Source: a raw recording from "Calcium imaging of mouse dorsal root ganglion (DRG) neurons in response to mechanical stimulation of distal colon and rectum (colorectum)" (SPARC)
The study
The authors took the colorectum with its nerves and T12 to S1 DRGs from mice, kept them in warm Krebs solution, and imaged ganglia during mechanical, then chemical, stimulation of the colorectum, to characterise its sensory neurons and map where they lie.

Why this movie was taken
It is one of many routine recordings, not chosen for what it shows. It films the L6 DRG of a male mouse (25.8 weeks, saline group). VGLUT2 neurons express GCaMP6f, which brightens when calcium rises. The stimulus, read from the file name, is probably graded distension (15 to 60 mmHg); onset times are not recorded. Only a small share of the neurons serve the colon. Top: widefield fluorescence, reduced in size. Bottom: the same field, aligned, showing each spot's rise over baseline relative to its surroundings (black none, white 7%), lightly smoothed; it hides field-wide changes, and movement, focus shifts or debris can light it up. Rings or crescents there during shifts are probably dust. 175 frames, one in 12 of 2100, cover about 35 s (timed from this mouse's other recordings), so brief events can be missed. Scale not recorded.

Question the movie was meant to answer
Do any neurons in this ganglion change their calcium signal during colorectal distension, and if so which and when?

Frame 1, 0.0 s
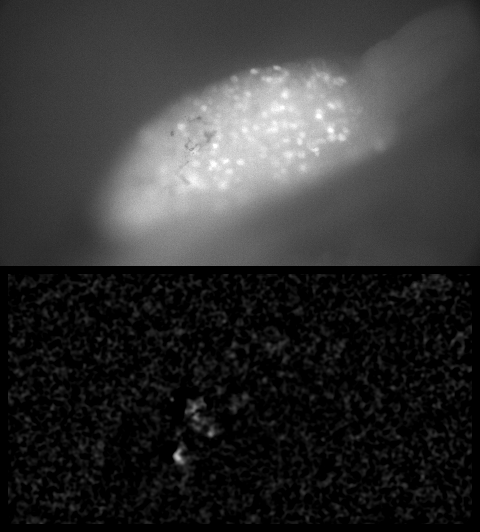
This L6 dorsal root ganglion houses the cell bodies of sensory neurons, each sending one branch to a peripheral target and another toward the spinal cord. The few that serve the colorectum reach it mainly through the pelvic nerve, as known from other work. When the gut wall stretches, mechanically gated channels depolarise their endings; if spikes reach the soma, voltage-gated calcium channels open and GCaMP6f brightens within a fraction of a second, then fades more slowly as calcium is cleared. Distension should therefore pick out a few scattered somata, with higher pressures perhaps recruiting high-threshold, potentially nociceptive afferents.

Here dozens of VGLUT2 neurons show as discrete bright somata over a hazy glow from deeper, out-of-focus cells, and a paler nerve or root leaves the ganglion at one end. Steady brightness partly reflects how much GCaMP6f each cell holds and its depth, so the brightest neurons are not necessarily firing. The ganglion looks quiet: no compact soma stands out in the change map. Its only strong patches are irregular and lie along dark strands on the ganglion, perhaps pigment cells or surface debris, so slight tissue movement explains them better than calcium entry. Whether distension has begun cannot be told.

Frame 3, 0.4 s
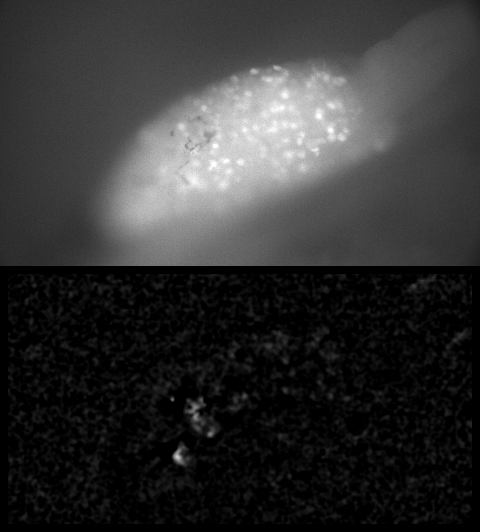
The ganglion stays quiet over this 0.4 s: no VGLUT2 soma brightens above the flicker, so there is no sign yet of a neuron answering gut stretch. This is too short a stretch to judge responsiveness, because the colon may not be distended yet, and most neurons here probably serve skin, muscle or other viscera and would stay silent anyway.

The irregular patches along the dark strands hold the same shape, place and roughly the same strength. A brief burst of spikes would probably have begun to fade as the soma cleared its calcium, whereas sustained firing could hold a signal up. Their ragged outlines, next to darkened areas, still favour tissue sitting slightly displaced from its baseline position. A faint, diffuse lift among the somata near the ganglion's upper margin outlines no single cell and is too weak to count as activity.

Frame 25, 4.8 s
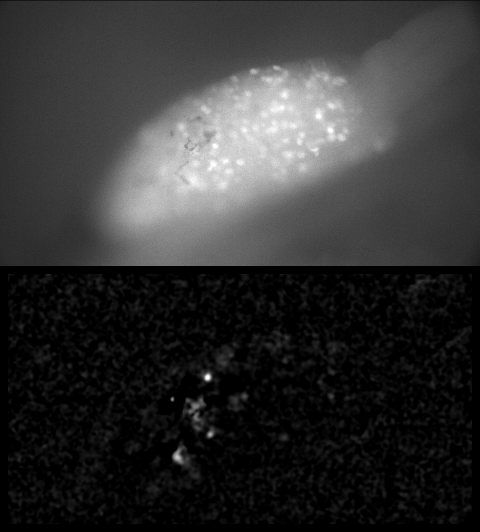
One VGLUT2 neuron has switched on, the first convincing soma response here. It lies between the dark strands and the ganglion's upper margin. Silent at 0.4 s, it is clearly up by 0.8 s, strongest at about 1.8 to 3.8 s and smaller by 4.8 s. The signal is compact and its soma brightens by up to about 14% against its surroundings while neighbouring somata stay flat, so calcium entry explains it better than movement.

The fast rise fits spikes reaching the soma and opening voltage-gated calcium channels. In this kind of preparation one spike lifts GCaMP6f by a few percent and fades in 1 to 2 s (PMC6513768), so a rise this large and long, with dips near 1.4 and 2.4 s, suggests repeated firing. The ganglion itself sits still, although a filling colon would probably tug on it through the nerves. Distension may therefore not have begun, and spontaneous firing is at least as likely as stretch.

A compact spot over a soma beside the strands wanes to about 2.4 s and is stronger again by 4.2 s, while the ragged patches near it persist almost unchanged. It might be active too, but its setting leaves doubt.

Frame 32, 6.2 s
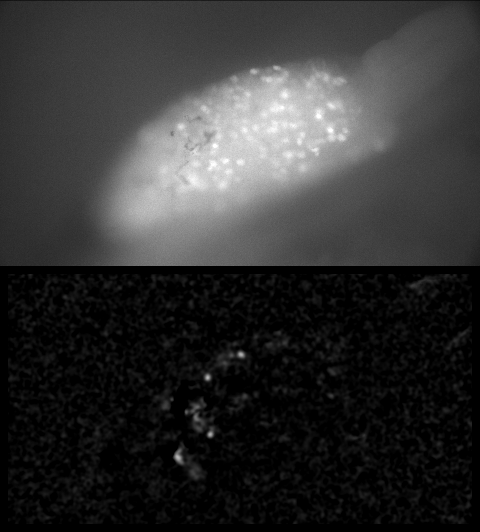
A second VGLUT2 neuron switches on as the first winds down, probably just as the gut is first distended. It lies nearer the ganglion's upper margin, at the end of a diffuse lift. Its soma is slightly raised at 5.4 s, then becomes a compact, soma-sized spot at 6.0 to 6.2 s, about 7% above baseline, as expected if a spike or two, then several more, load it with calcium.

The whole ganglion slips slightly at about 5.0 s and stays displaced. In a mouse S1 ganglion recorded under graded distension the tissue also moves at 5.0 s, so the slip probably marks the first pressure step, the filling gut tugging on its nerves. The second neuron follows within about 0.4 s, as a low-threshold stretch afferent would, but one coincidence does not prove it.

The first neuron fired before the slip and fades straight through it, while pumps and exchangers clear its calcium, so this step did not evoke its firing.

Diffuse patches appear beside the strands and along the nerve's edge with the slip. They outline no soma, so displacement explains them better than activity.

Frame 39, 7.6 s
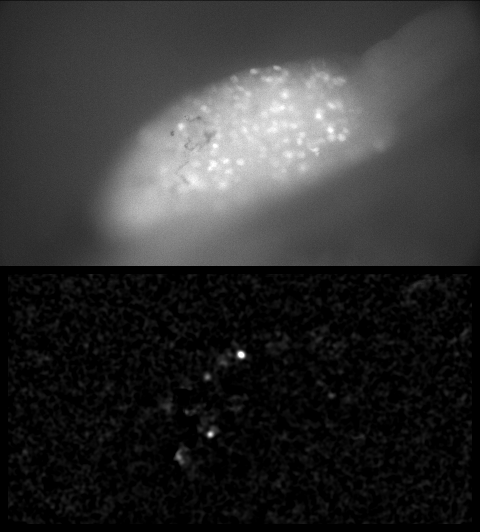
The second VGLUT2 neuron, near the upper margin, has fired again, more strongly, so its response is now convincing. Its first calcium rise fell to about a third by 6.8 s. It then returned by 7.2 s and jumped to the brightest signal in the ganglion at 7.4 to 7.6 s, nearly twice the first. The small first transient fits one or a few spikes, quickly cleared, and the larger one probably a burst whose calcium adds up faster than it is removed. Movement explains this poorly, because the ragged patches along the strands weaken as this soma brightens.

The first neuron keeps fading slowly, consistent with calcium clearance or dwindling firing. A compact spot beside the strands, over a visible soma, persists and brightens slightly as neighbouring patches recede. It could be a third active neuron, but residual displacement is still possible. A bright soma on the margin side of the strands also begins to brighten from about 6.8 s, yet patches along the strands change at the same time, so it may simply be uncovered.

The ganglion holds its slightly displaced position, so the pressure is probably being held and a slowly adapting ending could fire in such bursts. Spontaneous firing remains possible.

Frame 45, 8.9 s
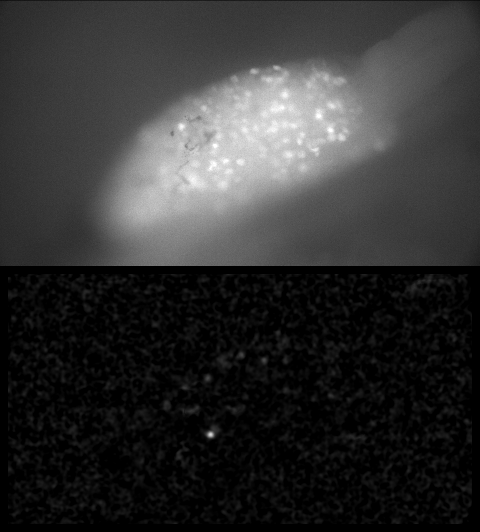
The second VGLUT2 neuron has stopped its burst and is clearing the calcium. Its signal falls smoothly from the brightest in the ganglion at 7.6 s to barely above background at 8.9 s, with no new jump. This fits channels closing as spiking ends, while pumps, exchangers and mitochondria remove calcium and GCaMP6f unbinds it. The fall takes only about a second, so the first neuron's much slower fade probably included some continued firing, unless that cell clears calcium more slowly.

The soma beside the strands carries the strongest signal in the change map and barely changes while the ragged patch nearby almost vanishes. That separation from the movement signal makes a third active neuron more likely, perhaps firing tonically.

The bright soma on the margin side of the strands keeps brightening in the raw image, to about 8% above its earlier level. The rise is soma-centred, but it comes just as the strand patches change, so calcium entry and uncovering cannot be separated.

Two faint spots beyond the second neuron at 8.9 s are too weak to count. The second neuron quiets although the ganglion stays slightly displaced, so if pressure is still held, the ending has paused or adapted rather than lost its stimulus.

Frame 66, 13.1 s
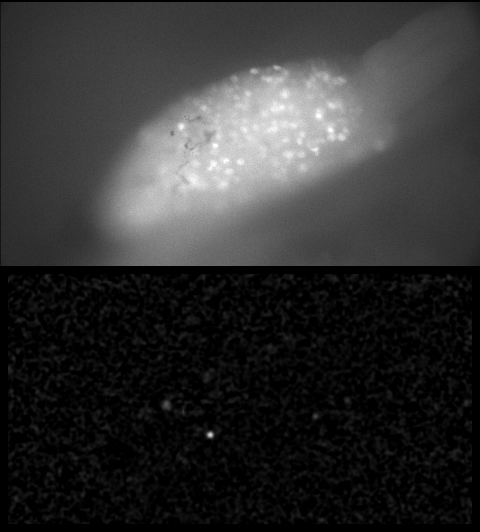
The second VGLUT2 neuron, near the upper margin, keeps firing in short bursts. It is up at 9.7 to 10.3 s, lost by about 11 s, back at 11.7 to 12.1 s and nearly gone by 12.5 s, probably from a few spikes each time, soon cleared. The ganglion returns to its starting position at about 9.9 s and slides away again, further than before, from about 11.3 s. This probably marks the end of one pressure step and the start of a higher one. The 11.7 s burst follows that second slide within about 0.4 s, as a stretch-sensitive ending would, although the 9.7 s burst has no such trigger.

The soma beside the strands keeps its calcium raised throughout, dipping slightly around 11 to 12 s and recovering by 13.1 s. The ragged strand patches come and go, then largely disappear, so displacement explains this soma poorly; repeated spiking that keeps pace with calcium removal is more likely. The first neuron has faded almost to background.

A broader, dimmer spot appears across the strands by about 12 s and holds. It lies by a dark speck, outlines no sharp soma and arrives with the slide, so displacement explains it better than a deeper neuron.

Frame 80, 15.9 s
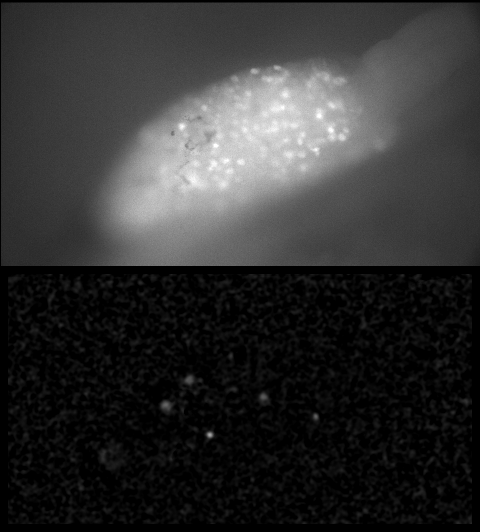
The second VGLUT2 neuron, near the upper margin, fires another burst, its strongest since 7.6 s. Its soma is up by 13.5 s, peaks around 13.9 to 14.1 s, falls through 14.9 s and is lost by 15.5 s. A short run of spikes probably loads calcium faster than the cell removes it, then clearance takes over within about a second. This is the third burst in a row spaced about 2 s apart. The ganglion stays displaced throughout, so the pressure is probably held while the ending first fires, then falls silent, as adaptation or slackening wall tension would produce.

A neuron in the half of the ganglion nearest the nerve shows its first clear calcium transient. A compact spot over its soma grows from 13.1 s, peaks near 13.5 s at about 4%, is nearly cleared by 15.5 s and rises again at 15.9 s. This fits one or a few spikes, then new firing, and begins well after the slide near 11.3 s, so it does not mark a pressure onset.

The soma beside the strands stays raised but dims gradually, as expected if tonic firing slows. The broad spot across the strands persists, and similar spots and a faint ring appear by 15.9 s with a small shift; dust or displacement explains them better than neurons.

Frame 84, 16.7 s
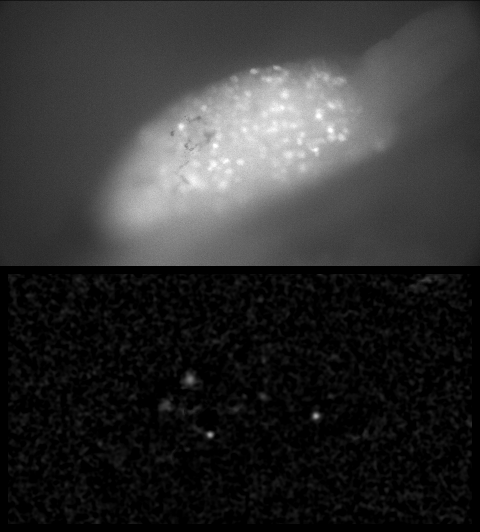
The VGLUT2 neuron in the half of the ganglion nearest the nerve has switched on more strongly, after its small transient near 13.5 s. Its signal climbs quickly from weak at 15.9 s to strong by 16.3 s, then holds to 16.7 s. It stays compact over a visible soma, so calcium entry during a run of spikes is the best explanation. The plateau probably means that firing continues, though slow clearance could prolong it.

The ganglion settles back towards its starting position at about 16.2 s, probably as the pressure is released. The nerve-half neuron's rise begins just before this and continues through it, so a pressure increase is an unlikely trigger. Firing on release, a gut contraction or spontaneous activity could each explain it. The second neuron stays quiet through the release, as a stretch-driven ending should.

The soma beside the strands stays raised with little change, consistent with tonic firing.

Most of the broad spots and the faint ring fade as the tissue settles, which supports dust or displacement. The strand patch that strengthens is ragged, and texture appears along the nerve, so movement probably explains both.

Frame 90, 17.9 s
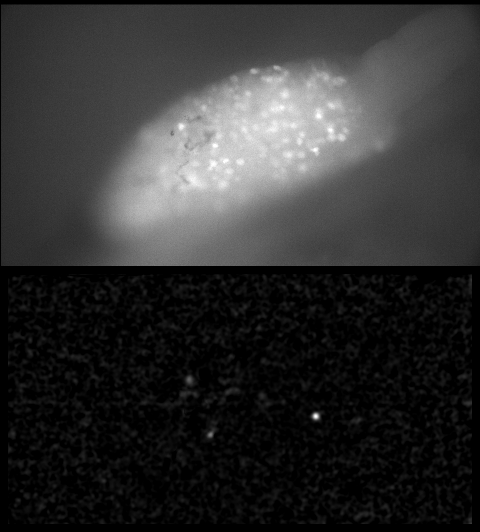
The neuron in the nerve half of the ganglion is still loading calcium, so it is firing on rather than coasting on a brief burst. Its signal climbs further from 16.7 s, becomes the strongest in the ganglion and is still rising slightly at 17.9 s, with its soma visibly brighter in the raw image too. Once spiking stops, the second neuron clears its signal within about a second; this cell has stayed up for more than 1.5 s and grown, so continued spiking that outpaces calcium removal is likely. The ganglion rests near its starting position for most of this time, as if between pressure steps. Sustained stretch therefore explains the firing poorly; an after-discharge, gut contraction or spontaneous activity fits better.

The second neuron stays quiet during the same rest, as expected of an ending that fires only when stretched.

The soma beside the strands remains raised but dims slightly, perhaps as its tonic firing slows. Its smeared outline at 17.9 s coincides with the ganglion sliding away again, so that last change is uncertain.

The strand patches and the broad spot weaken while the nerve-half neuron brightens, separating its response from movement.

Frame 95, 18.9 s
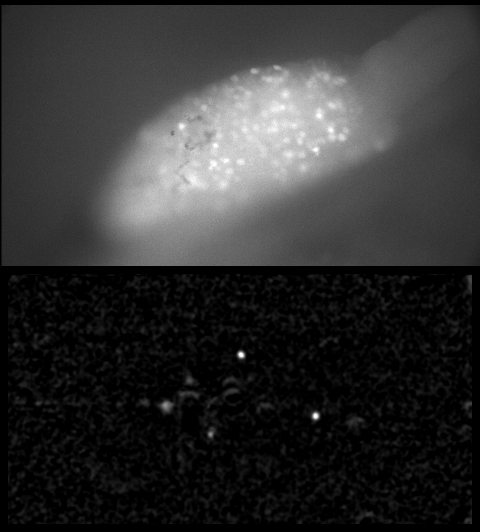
The second VGLUT2 neuron, near the upper margin, enters a new burst just as the colon is probably stretched again. The ganglion slides at about 17.9 s, roughly twice as far as at 12 s, and stays there. This neuron, silent since about 15.5 s, steps up at 18.1 s, holds briefly, then climbs steeply to rival the strongest signal in the ganglion by 18.9 s. The build-up over about 0.8 s fits spikes arriving repeatedly, perhaps at a rising rate, so that calcium enters faster than pumps and exchangers remove it. It was active soon after the slides near 5.0 and 11.3 s too and silent in the rest just before this one, which makes a stretch-sensitive afferent the best reading.

The nerve-half neuron was already firing before the slide and rises only slightly across it, now more than 2 s after switching on, so this step did not recruit it. The soma beside the strands holds a weaker, nearly steady signal.

A broad spot beside the dark speck returns along with crescents, so dust or displacement explains it better than activity. The upper-margin signal stays compact and keeps rising after those features level off, favouring calcium entry.

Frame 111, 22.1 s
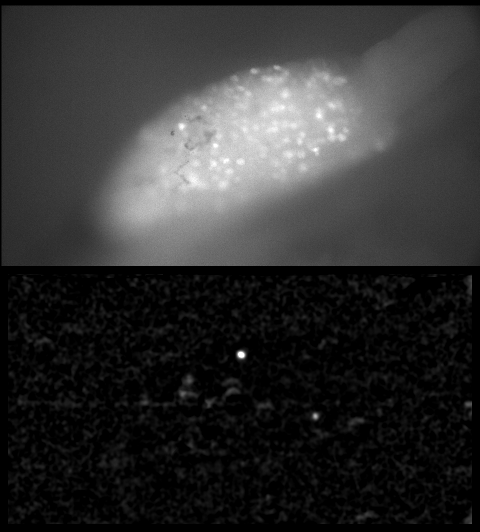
The second VGLUT2 neuron, near the upper margin, now fires in longer, stronger bursts while the ganglion stays displaced, probably by a higher held pressure. Its calcium builds to a peak near 20.3 s, above any earlier burst, falls by more than half by 21.5 s, then climbs back by 22.1 s. Spiking probably paused long enough for pumps and exchangers to remove part of the load, then a new run reopened calcium channels before clearance finished.

The nerve-half neuron holds until about 20.5 s, then dims gradually and remains above background, as expected if its firing slows. It began before this displacement and wanes during it, so it does not follow the presumed pressure.

The soma beside the strands loses its signal steadily from about 19.5 s and is close to its lowest level by 22.1 s. The loss is compact and soma-shaped, and it proceeds while the ganglion hardly moves, so falling calcium explains it better than displacement. Its earlier tonic firing therefore looks real and has now probably slowed or stopped. The broad spot by the dark speck fades over similar seconds, but it has no soma outline.

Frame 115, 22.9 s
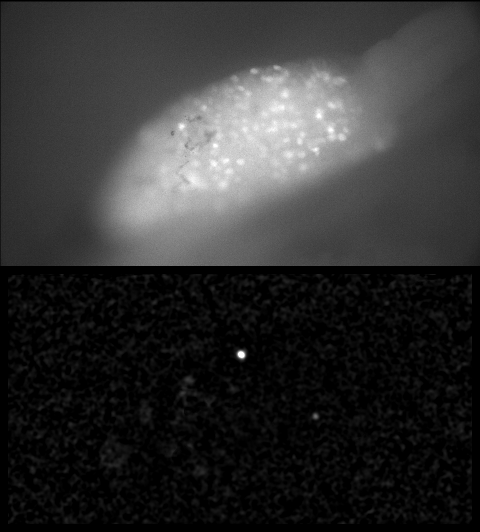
The second VGLUT2 neuron, near the upper margin, sustains its renewed burst. Its calcium stays strongly raised throughout this 0.8 s, about as long as it took to clear earlier bursts almost completely, so spikes are probably still arriving and calcium entry is at least matching removal. The signal is at the top of the map's range, but the raw soma brightness also holds level. The ganglion slides most of the way back at about 22.6 s, probably as pressure is released, and calcium has not yet begun to follow.

The nerve-half neuron keeps dimming and is now only modestly above background, as expected if its firing has slowed or stopped and pumps and exchangers are clearing what remains. The two cells part ways under what is presumably the same gut pressure, so they have different drives or different adaptation.

The crescents and strand patches fade together as the tissue settles, while the second neuron's signal does not, separating its activity from movement. The soma beside the strands stays low although the ganglion has returned, so its lost signal was probably a real fall in calcium rather than displacement.

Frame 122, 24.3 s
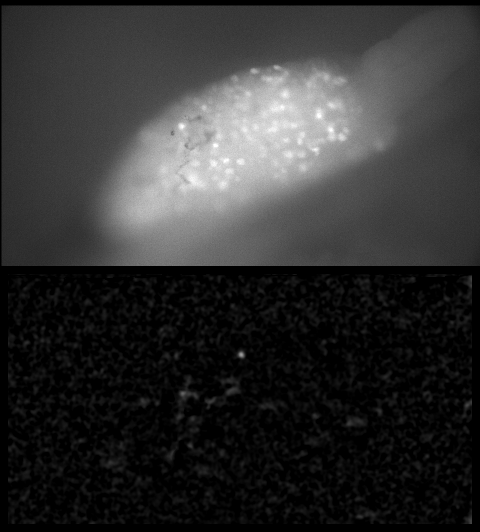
The second VGLUT2 neuron, near the upper margin, winds down its long burst after the ganglion slid back at about 22.6 s, probably because the colon is no longer stretched. Its signal begins to fall just after 22.9 s and drops smoothly to about a third by 24.3 s, with no new jump. Spikes have probably stopped or become sparse, so its calcium channels stay mostly shut while pumps, exchangers and mitochondria remove the load. The fall is somewhat slower than after the short bursts, as a larger load or a few late spikes would produce.

The nerve-half neuron continues the decline that began near 20.5 s and is only faintly above background by 24 s. Such a drawn-out fall probably included slowing spikes as well as clearance, and it started well before the release, so lower pressure did not cause it.

The strand patches return as ragged streaks from about 23.7 s, and more appear as the ganglion jumps away again at about 24.3 s, so displacement explains them. The second neuron's fall began well before that jump, favouring real calcium loss.

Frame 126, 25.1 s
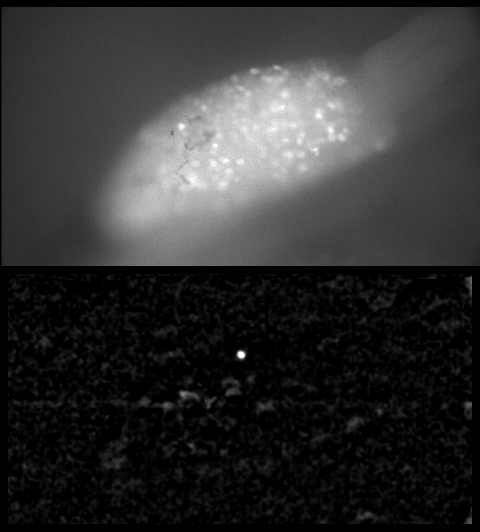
The second VGLUT2 neuron, near the upper margin, starts firing again as the colon is probably stretched once more. The ganglion jumps at about 24.2 s to its furthest displacement so far. The neuron's calcium is still falling at 24.5 s, jumps by 24.7 s and has roughly tripled by 24.9 s. Such a steep rise fits a new run of spikes reopening calcium channels before pumps and exchangers had finished clearing the last load.

This is the fourth time the neuron has become active within about half a second of such a slide, after those near 5.0, 11.3 and 17.9 s. Spontaneous bursting would rarely line up so well, so a stretch-sensitive colonic ending that recovers quickly between steps is the best explanation, although the pressure itself was not recorded.

No other soma clearly joins it. The nerve-half neuron keeps fading across the jump, so it is not driven by the same stretch, and the soma beside the strands stays low.

The strand patches strengthen with the jump while the second neuron's calcium rise comes after it, so displacement explains them but not its compact signal.

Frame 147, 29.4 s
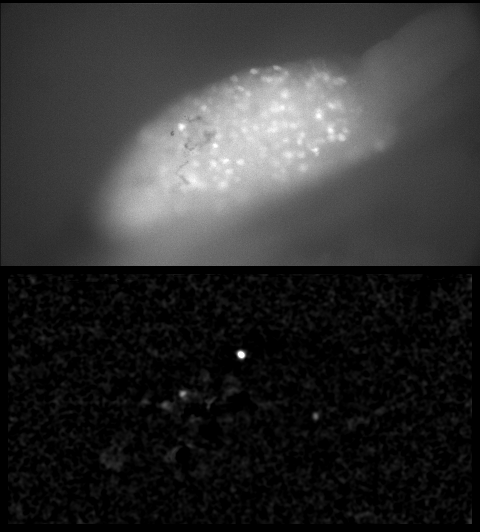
The second VGLUT2 neuron, near the upper margin, keeps bursting with only partial pauses while the ganglion stays at its furthest displacement, probably under the highest pressure yet. Its calcium stays high to about 26.5 s, falls by about half by 27.4 s, rebounds at 27.6 to 27.8 s, falls again by 28.6 s and recovers strongly by 29.2 s. Three runs of spikes, each interrupted before clearance finishes, explain this better than one slowly weakening train. The pauses within a steady displacement suggest fluctuating wall tension or intrinsic bursting on top of the stretch.

The nerve-half neuron is stirring again. Its compact signal is faintly up from about 27.2 s, stronger at 28.4 s and stronger still by 29.4 s, suggesting a few new spikes.

The compact spot at the strands at 29.4 s lies over the bright soma on their margin side, not over the soma thought to fire tonically, which stays at its lowest level. The margin-side spot emerges from the ragged patches as the ganglion slides back at about 29.3 s, so its activity cannot be separated from displacement. A crescent that appears then is probably dust.

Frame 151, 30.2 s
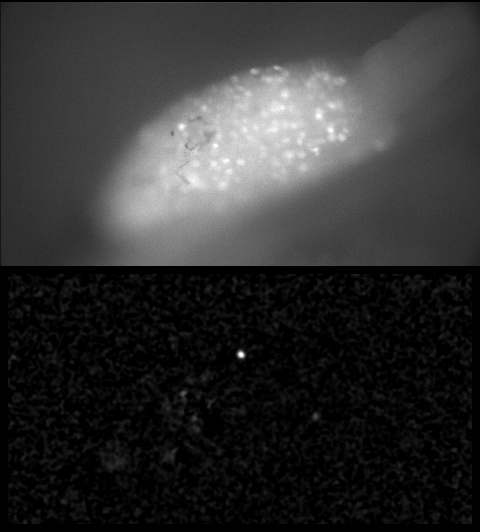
The second VGLUT2 neuron, near the upper margin, is already losing calcium as the ganglion settles back, probably because the colon is being emptied of pressure. Its soma looks steady in the change map only because the signal sits at the top of the map's range; in the raw image its brightness falls by about a third between 29.4 and 30.2 s. Spikes have probably stopped or become sparse, so pumps and exchangers now outpace calcium entry. The neuron also wound down after the slide back near 22.6 s, which supports an ending that follows stretch.

The nerve-half neuron's weak signal does not build. It stays compact over its soma but dims by 30.2 s, more like a few spikes being cleared than the sustained run seen from about 16 s.

The spot over the soma on the margin side of the strands fades in the map together with the broad spot near the dark speck. That shared decline favours displaced tissue settling. The soma that earlier looked tonically active shows no signal.

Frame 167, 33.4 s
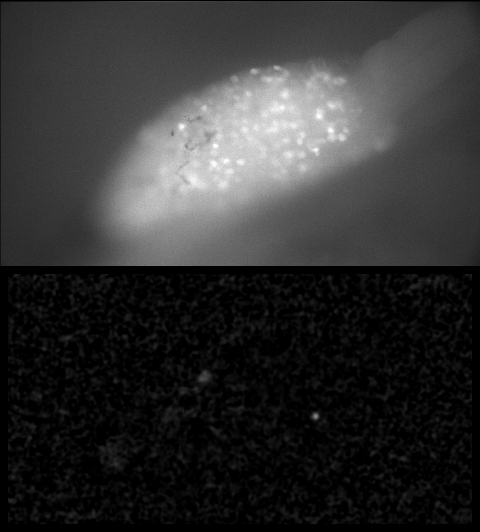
The ganglion's activity passes from one neuron to another after the colon has probably been released. The second VGLUT2 neuron, near the upper margin, stops spiking and clears its calcium: its signal falls steadily from 30.2 s to a small remnant by 31.8 s and is nearly gone by 32.4 s. It shows no new burst while the ganglion rests, as expected of a stretch-driven ending.

The nerve-half neuron, close to background by about 31.6 s, rises again at 32.0 s and is the strongest at 32.8 to 33.4 s. Its signal is compact over its soma, so a new run of spikes is probably loading calcium. No slide accompanies it, so spontaneous firing, an after-discharge or a gut contraction explains it better than distension.

A softer spot between the strands and the upper margin emerges from about 31.2 s and holds to 33.4 s. It is nearly twice as wide as the first neuron's signal and centred towards a neighbouring soma, so it is probably a deeper cell or refocused tissue rather than the first neuron firing again. The soma beside the strands, low since about 22 s, brightens faintly around 32.4 to 32.8 s as the strand patches vanish, perhaps resuming slow firing.

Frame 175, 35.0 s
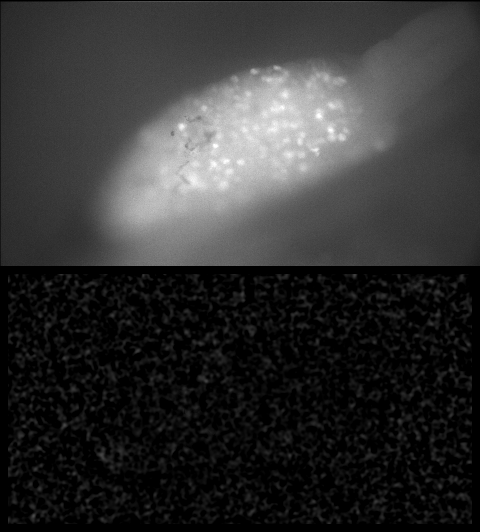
The ganglion falls quiet as the recording ends. The nerve-half neuron has probably stopped or slowed its firing, so pumps and exchangers overtake calcium entry: its compact signal fades steadily from 33.6 s to a trace at 34.8 s. The second neuron, near the upper margin, shows no new burst while the ganglion rests.

The soft spot near the first neuron weakens, lingers to 34.8 s, then drops into background by 35.0 s as the map's grain changes, so that last step is probably not biological. The soma beside the strands brightens weakly again around 33.8 to 34.4 s, only hinting that its firing has resumed.

Across the movie, the second neuron became active after each of four ganglion slides, near 5.0, 11.3, 17.9 and 24.2 s, and fell quiet or wound down after the last three ended. The slides probably mark the four distension steps, so it is a likely stretch-sensitive colonic afferent. The nerve-half neuron clearly fires but ignores the steps, and the first neuron's early transient came before them. Neither can be called a distension response from this record.

